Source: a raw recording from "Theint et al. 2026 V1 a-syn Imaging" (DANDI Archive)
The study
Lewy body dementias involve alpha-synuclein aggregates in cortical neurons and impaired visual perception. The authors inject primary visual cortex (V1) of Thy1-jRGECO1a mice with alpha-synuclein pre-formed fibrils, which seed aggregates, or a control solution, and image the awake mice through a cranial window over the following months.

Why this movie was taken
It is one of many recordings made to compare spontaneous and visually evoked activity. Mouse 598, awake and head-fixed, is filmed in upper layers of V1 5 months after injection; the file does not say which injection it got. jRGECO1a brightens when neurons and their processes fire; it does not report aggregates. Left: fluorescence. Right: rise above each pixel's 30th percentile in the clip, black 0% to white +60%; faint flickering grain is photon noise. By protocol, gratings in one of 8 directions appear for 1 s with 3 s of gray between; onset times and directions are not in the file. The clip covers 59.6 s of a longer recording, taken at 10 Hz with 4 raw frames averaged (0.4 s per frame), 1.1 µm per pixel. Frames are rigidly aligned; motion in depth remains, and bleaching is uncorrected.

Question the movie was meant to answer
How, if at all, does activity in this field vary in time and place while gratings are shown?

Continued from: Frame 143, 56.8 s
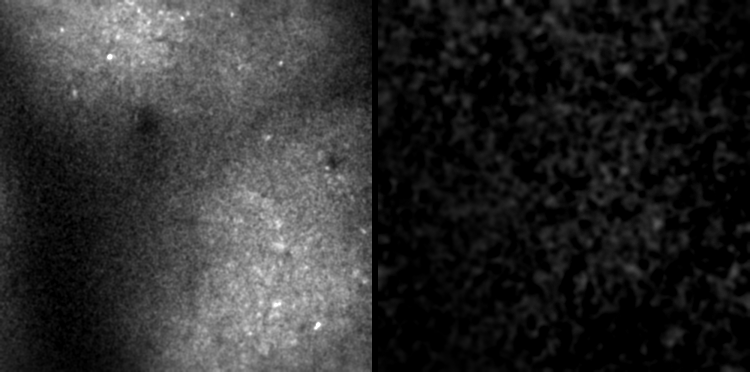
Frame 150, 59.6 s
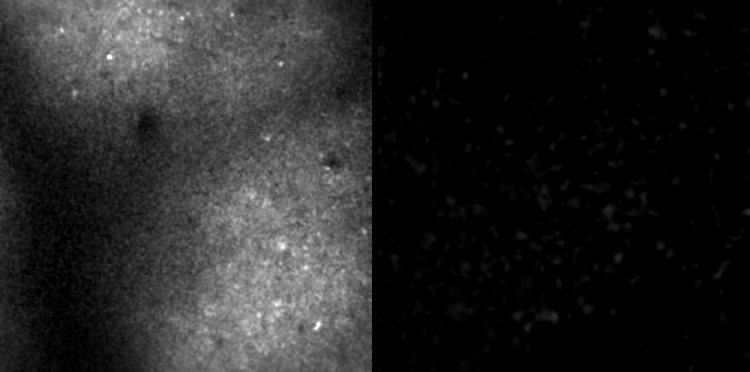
V1 ends the clip with two brief neuropil rises, little somatic firing, and then near silence. At 57.2 s a compact, probable soma near the top of the upper patch brightens on top of the broad rise, with a weaker spot near the lower base. The soma has lost about half its signal by 57.6 s and the neuropil has collapsed, so any discharge was short. By 58.4 s neuropil rises again, by about 10% in the lower patch and half that in the upper, with two weak soma-sized spots, which fits more local synaptic drive. It recedes by 58.8 s, and only faint signal remains at 59.6 s; bleaching makes these late rises look smaller than they are.

Across the clip, shared neuropil fluctuations keep about the same relative size, but the number of cells active at once falls to roughly a quarter. The basal neuron still reached its early amplitude at 48.0–49.6 s, so bleaching alone does not explain that fall; lower arousal, adaptation or chance could.

Neuropil shows no 4 s rhythm. The number of active cells carries a weak one, mainly in the first 28 s, so a grating contribution is possible but unproven, and spontaneous firing accounts for most events at least as well.

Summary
Excitatory neurons in upper-layer V1 carry jRGECO1a, so spikes that open calcium channels brighten somata. Neuropil pools signal from many dendrites and axons. Here, scattered neurons fire briefly over shared neuropil rises of about 5–15% that run nearly in step in both patches. One basal neuron in the lower patch dominates: it signals in about a dozen separate episodes, from 1.6–3.6 s to 51.6 s, the longest at 20.8–24.0 s. A wider set joins at 3.6 s, and the largest neuropil rise of the clip, with another sparse set, comes at 5.6–6.4 s. Cells in both patches then fire in staggered bursts at 7.6–8.4 s. Neuropil rises at 10.0 s just before a few somata brighten at 10.4 s. Six lower-patch cells respond at 17.6 s, more cells at 22.4–22.8 and 26.4–27.2 s, and a neuron at the upper patch's top edge bursts at 35.6–36.0 s. Strong firing passes from upper to lower cells at 46.4–48.4 s, and a last small set appears at 51.6 s. Over the minute, the number of cells active at once falls to about a quarter, although neuropil fluctuations keep their relative size. Bleaching of about 14% makes the start look too active and late neuropil rises too faint.

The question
The movie answers this partly. Activity clearly varies in time and place: one basal neuron fires again and again, other cells join in changing sets at 3.6, 5.6–6.4, 17.6 and 26.4–26.8 s, and firing thins out after about 28 s. Whether gratings caused any of it stays open. Neuropil, which in mouse V1 answers gratings more reliably than cells do [PMC5519560], shows no 4 s rhythm here, although two other mice filmed under the same protocol show one clearly; a locked rise of about 3% should have been visible, a smaller one not. The number of active cells does carry a weak 4 s modulation, with peaks near 2.4, 6.4, 10.4, 14.4, 22.4 and 26.4 s. Shuffled timing matches it about once in a hundred tries, other nearby periods do not show it, and two clips of this mouse before a black screen do not either. But it is confined to the first 28 s, misses 18.4 s, and sets at 3.6, 8.4 and 51.6 s fall off it. A small grating contribution early in the clip is therefore possible; spontaneous firing explains most events at least as well.

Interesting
1. One basal neuron fires far more often than any other cell, in about 20% of frames, and its longest run outlasts a 1 s grating. It may be broadly tuned, strongly connected or unusually excitable. Neighbours 11–12 µm away sometimes fire just before it (10.4 then 11.2 s; 46.8 then 48.0 s), but a cell this active would follow neighbours often by chance. Confidence is high that it is one recurring cell, low that the neighbours are linked to it. Stimulus times, a longer recording and shuffled-timing tests, then single-cell optogenetic stimulation, would tell.

2. Neuropil and somatic firing can part ways: neuropil rises before somata at 3.2–3.6 and 10.0–10.4 s, bursts at 7.6–8.4 s come with little neuropil change, and rises at 32.8 and 42.8 s recruit almost no somata. Network-wide input and cell-specific drive may alternate. Confidence is moderate, because the tissue stays about equally sharp in these frames. Pupil and running records, with a calcium-independent reference label for motion, would test this.

3. A bright body near the lower base persists from 0.0 to 59.6 s without a matching rise. It may be lysosomal indicator, which colocalizes with LAMP-1 in V1 neurons [PMC4846379] and is also reported in Thy1-jRGECO1a lines [PMC6181368], lipofuscin or an unresponsive cell. Confidence is high that it is inactive here, low about its identity. Spectral imaging and LAMP1 staining would help.

